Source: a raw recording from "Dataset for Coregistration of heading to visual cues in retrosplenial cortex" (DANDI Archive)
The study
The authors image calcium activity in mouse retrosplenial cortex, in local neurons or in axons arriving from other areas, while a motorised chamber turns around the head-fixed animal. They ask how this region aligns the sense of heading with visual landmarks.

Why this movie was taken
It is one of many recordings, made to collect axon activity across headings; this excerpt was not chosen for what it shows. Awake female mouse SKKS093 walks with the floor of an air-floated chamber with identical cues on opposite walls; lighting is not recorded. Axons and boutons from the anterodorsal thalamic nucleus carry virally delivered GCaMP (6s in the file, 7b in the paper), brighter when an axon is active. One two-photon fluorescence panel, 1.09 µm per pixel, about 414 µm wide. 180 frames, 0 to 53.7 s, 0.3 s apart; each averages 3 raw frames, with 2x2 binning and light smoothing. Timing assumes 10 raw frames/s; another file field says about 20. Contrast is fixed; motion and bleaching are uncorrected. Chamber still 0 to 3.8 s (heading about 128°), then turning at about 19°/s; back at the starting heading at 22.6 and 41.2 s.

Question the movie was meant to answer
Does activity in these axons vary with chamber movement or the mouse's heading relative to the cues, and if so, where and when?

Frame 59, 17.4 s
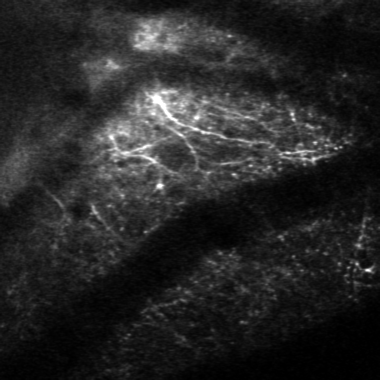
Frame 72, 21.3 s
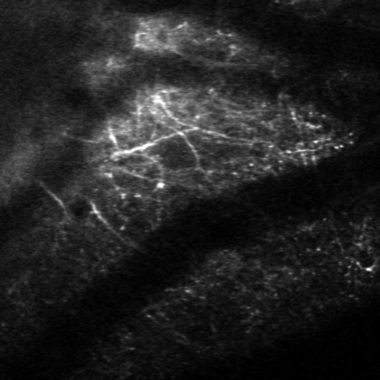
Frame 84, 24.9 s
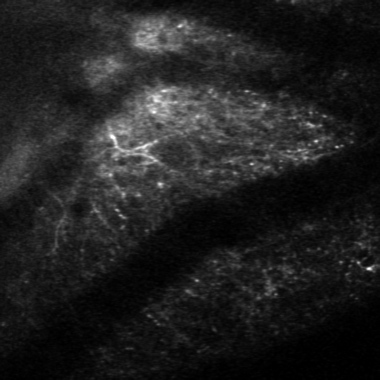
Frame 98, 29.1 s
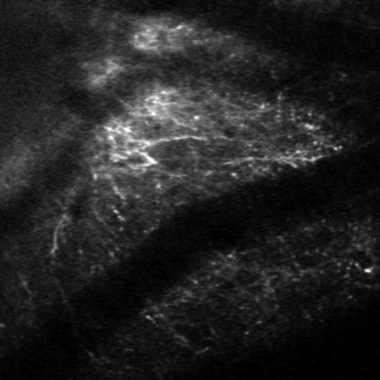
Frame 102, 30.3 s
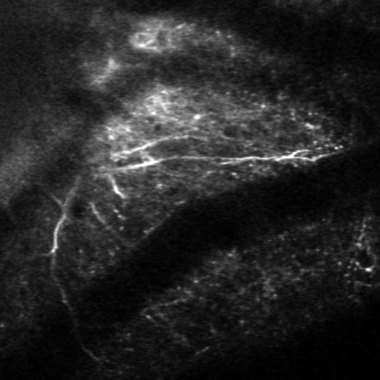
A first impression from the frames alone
Three thalamic branches fire again about half a turn later, at the heading facing the identical opposite cue. Seen: the diagonal axon is bright at 17.1 to 19.8 s and relights on closely the same path at 27.0 to 27.6 s. The straight branch of 21.3 s lies almost on the arched branch of 29.1 to 32.1 s, a match the notes did not make. The lower arm of the fork at 42.6 to 42.9 s relights at 52.5 s. The lags are about 9 to 10 s, near 180° at 19°/s, and the first two keep their order. The summary also counted more opposite-heading than same-heading repeats (10 against 4). Known: anterodorsal head-direction cells classically have one preferred direction, whereas two-direction cells are described in dysgranular retrosplenial cortex in two-fold symmetric rooms. Inference: the symmetric cues may flip the internal heading by half a turn, or some inputs may carry a two-fold cue signal. The pairs are few, chosen by eye and not independent. They would not be half-turn repeats if the true frame rate is 20/s.

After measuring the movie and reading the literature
Half-turn repeats of thalamic axons: no general rule
Two of three listed thalamic nerve fibres did light up again about half a chamber turn later, but across the field such repeats were no commoner than expected, in this movie or in four others, and the matching wall cues may have been in darkness.

The first reader saw three thalamic branches relight about half a chamber turn after first firing, and proposed that identical opposite cues flip the internal heading or give some inputs a two-fold signal. The decisive tests (cue removal, a light log, decoding over the whole recording) could not be run here, so the cause is untested.

What is seen: two of three pairs hold. The diagonal axon, brightest at 19.2 s, returns weakly at 27.0-29.1 s on the same path; the lower fork arm, bright at 42.9 s, returns at 52.5 s. The third pair is a mismatch: straight and arched branches part beyond a shared left segment, and the straight path itself returns about 215° later. Against my reading, the lower fork arm was also lit at 34.2 s, so one path repeated twice near half a turn, and 3 of the 5 intervals I traced lie at 150-210°. Two of those three were chosen for that lag.

An unselected count does not support a general rule. In 4054 active pixels, peak pairs 150-210° apart occur at 1.01 times expectation (0.84-1.20), and in none of four other thalamic-axon movies is there an excess (0.64-0.95). The same test finds full-turn excess in three of those four. Half-turn repeats planted in a tenth of tiles would give about 1.46; 5% is borderline. The test also shows sharp excesses at unrelated lags, so its intervals are too narrow.

A coherent flip is unlikely but not decoded: paths lit together at 19 s return at 27-28, 31 and 32 s, and the fork's arms dissociate. Broad calcium events leave some room for differing preferred directions.

The clip was probably dark. Lights change only between repeats; as turning starts, background falls in three of four dark patches here and rises in the same field's other clip, while tissue brightens in both. Yet two other probably dark clips keep full-turn repeats, so darkness alone does not explain their absence here. Averaging and smoothing cannot make a 9 s lag but can merge fibres, and 2.7 turns give few chances to repeat.

The best account, inferred at about 65%, is ordinary: head-direction axons loosely tied to the chamber, paired by eye in a dense mesh. Drift and loss of directional specificity are published for thalamic head-direction cells. The source paper used these cues for this test and reports one-peaked thalamic axons; symmetric tuning is known in retrosplenial cells. One unexplained fibre remains.

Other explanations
1. Whole internal heading flips by 180° (about 4%). For: lags near 180° on 2 paths. Against: no 180° excess in 5 of 5 axon movies; paths co-active at 19 s relight at different times (27-28, 31, 32 s); the two fork arms dissociate. Caveat: broad events let fibres with different preferred directions overlap, and no population decoding was done.
2. A minority of axons is two-peaked or cue-driven (about 8%). For: lower fork arm at about 34.2, 42.9 and 52.5 s. Against: no excess in 5 of 5 movies; paper's unimodal axons; probable darkness for the cue-driven form. Not excluded if rarer than roughly 5-10% of tiles.
3. Overlapping fibres or focus shift. Shown for 1 of 3 pairs (pair 2); cannot be fully excluded for the others, because axial motion was not measured.
4. Wrong clock (20 Hz). Unlikely: '3rpm' name, 19°/s and 125 s repeats all fit 10 Hz.
5. Processing. Three-frame averaging, 2x2 binning and smoothing cannot create a 9 s lag, but they can merge neighbouring fibres in this single plane into one path, and the 2.7-turn excerpt gives each fibre only one or two chances to repeat.

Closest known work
Nearest: PMC10082791 (opened): same dataset and same question; ADN axons unimodal under symmetric cues. This check agrees at population level; nothing new is left except one unexplained fibre.
PMC9485117 (opened, passages): mouse ADN cells without vision and olfaction stay tuned over single turns but drift coherently; freely moving, electrophysiology.
PMC9770022 (opened, passages): rat ADN cells keep firing but lose direction specificity in disorienting rotations, including head-fixed in the dark; there the animal turned, here the chamber.
PMC10060160 (opened, passages): mouse ADN calcium imaging, more drift in darkness.
PMC9761682 (opened, passages): symmetric multi-peaked cells in rat retrosplenial cortex, distinct from classic head-direction cells; not thalamic axons.
PMC10932540 (not opened, abstract in search): mouse ADN and retrosplenial head-direction signals nearly synchronous.

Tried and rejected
Raw frame correlation versus lag: dominated by slow baseline change and sub-pixel stripes. Detrended and rise-only versions: no 180° peak in main; a 360° peak in other6; the detrended form is shaped by the detrending. NMF (a check failed to run) cut the movie into time segments, so its lack of repeats means nothing. Darkest-3% trace replaced by separate patches.
Results that do not fit neatly: single-bin excesses at 435° and 585° in main (1.60, 1.68), 225° in other6 (1.65), 255° in other3 (2.23), 135° and 315° in other2 (1.75, 2.31). So the bootstrap, which resamples tiles and not time, understates uncertainty, and other excesses in that test (full-turn included) could partly reflect population bursts.
A diagonal-axon bump at 39 s is probably another fibre (r=0.39).
Not run: other repeats of this recording, decoding of population heading, light log, axial-motion estimate, cue removal.

